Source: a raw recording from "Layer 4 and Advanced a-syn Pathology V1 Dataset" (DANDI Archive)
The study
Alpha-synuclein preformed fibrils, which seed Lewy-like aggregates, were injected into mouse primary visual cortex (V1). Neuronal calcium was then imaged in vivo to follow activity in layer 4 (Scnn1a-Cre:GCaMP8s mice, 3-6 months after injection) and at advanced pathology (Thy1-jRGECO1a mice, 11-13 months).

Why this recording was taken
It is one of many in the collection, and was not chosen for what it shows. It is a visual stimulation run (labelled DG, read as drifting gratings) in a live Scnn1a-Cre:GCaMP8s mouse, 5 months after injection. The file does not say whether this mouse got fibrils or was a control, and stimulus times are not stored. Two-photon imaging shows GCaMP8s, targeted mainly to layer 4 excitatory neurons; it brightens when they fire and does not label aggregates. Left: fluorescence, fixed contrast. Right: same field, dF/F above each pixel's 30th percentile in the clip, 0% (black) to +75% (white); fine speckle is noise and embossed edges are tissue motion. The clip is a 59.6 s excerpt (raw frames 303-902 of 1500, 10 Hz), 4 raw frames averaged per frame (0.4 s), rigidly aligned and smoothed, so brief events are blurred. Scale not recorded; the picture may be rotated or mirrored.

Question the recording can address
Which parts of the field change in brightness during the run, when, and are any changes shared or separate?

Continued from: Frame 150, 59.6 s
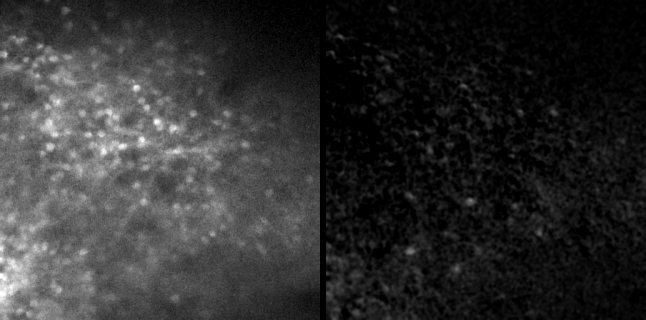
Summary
Layer 4 excitatory neurons receive visual input from the thalamus and pass it largely to layer 2/3. Their spiking admits calcium, which GCaMP8s reports. Throughout this excerpt, small and changing sets of neurons rose above baseline while most stayed near it.

From 0 to 12.8 s, activity passed between separately timed cells. After a lull at 14.4 s, several distant neurons switched on almost together at 16.0 s. A neighbouring column then joined in two steps at 17.2 and 17.6 s, and activity moved elsewhere by 19.6-20.4 s. A lower-field set stayed active through the 20s, lasting far longer than single brief transients, so those cells probably spiked repeatedly.

By 34.8 s the field was almost dark. Later activity was generally sparser, with brief shared rises near 36.4, 47.6, 52.8, 54.8 and 56.0-56.4 s, separated by lulls. It ended near quiet at 59.6 s. The diffuse rises reached about 20-30% and broadly scaled with local brightness, in sparse as well as cell-rich tissue. Some (36.4 and 52.8 s) were stronger in cell-rich tissue, which favours neuropil activity; others (16.0 and 47.6 s) were nearly even, which a light-level or focus change could also give.

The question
The movie answers this partly. Where and when brightness changes is clear: scattered central, upper-left, lower-left and lower-right somata change, mostly at separate times. Separate activity shows best when somata stay bright as the haze falls (18.0, 27.2 and 46.4-46.8 s) and when close neighbours move oppositely (20.4 s). Shared rises occur at 16.0, 36.4, 47.6 and 52.8 s, with field-wide drops at 27.2 s (about 8%) and 34.8 s (about 15%). How much of these shared changes is neural is unresolved. Neuropil in mouse V1 does fluctuate coherently over at least 200 µm, independently of the stimulus (PMC5519560, layer 2/3), and a spontaneous run from this mouse two months earlier shows field-wide fluctuations of similar size. Shared rises alone therefore do not mark gratings. Without stimulus times, grating responses cannot be separated from spontaneous firing. Without the animal's treatment or an aggregate label, nothing can be concluded about alpha-synuclein.

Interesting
First, three lower-field somata behave as a group. They are active together in the 20s and rise together again at 58.0 and 59.6 s; after subtracting the surrounding haze, their pairwise correlations here are about 0.8-0.9, against about 0.2 expected from time-shifted traces. They may share tuning or connections. By contrast, the lower-right cell and its dim companion are not correlated. One long shared episode dominates the group's correlation, so a true ensemble is uncertain; the full 1500 frames would test it.

Second, the central column is recruited in two steps, 0.4 s apart. This stagger is one averaged frame, so confidence is moderate; a grating bar crossing neighbouring receptive fields, differing tuning or local spread could cause it. Repeated gratings with logged times, receptive-field mapping and unaveraged 10 Hz traces could distinguish these.

Third, activity is sparser after about 30 s. Cells clearly above their surroundings number roughly 6-11 at a time in the first 30 s, about 3 from 30 to 50 s and about 5 in the last 10 s. Adaptation or lower arousal could explain this; bleaching fits the partial recovery poorly, and slight focal drift is possible, since fine detail weakens after about 26 s and some lower-left somata fall below baseline. The decline is fairly clear, its cause is not. Event rates across the full run, with pupil, running and axial-position records, would help.

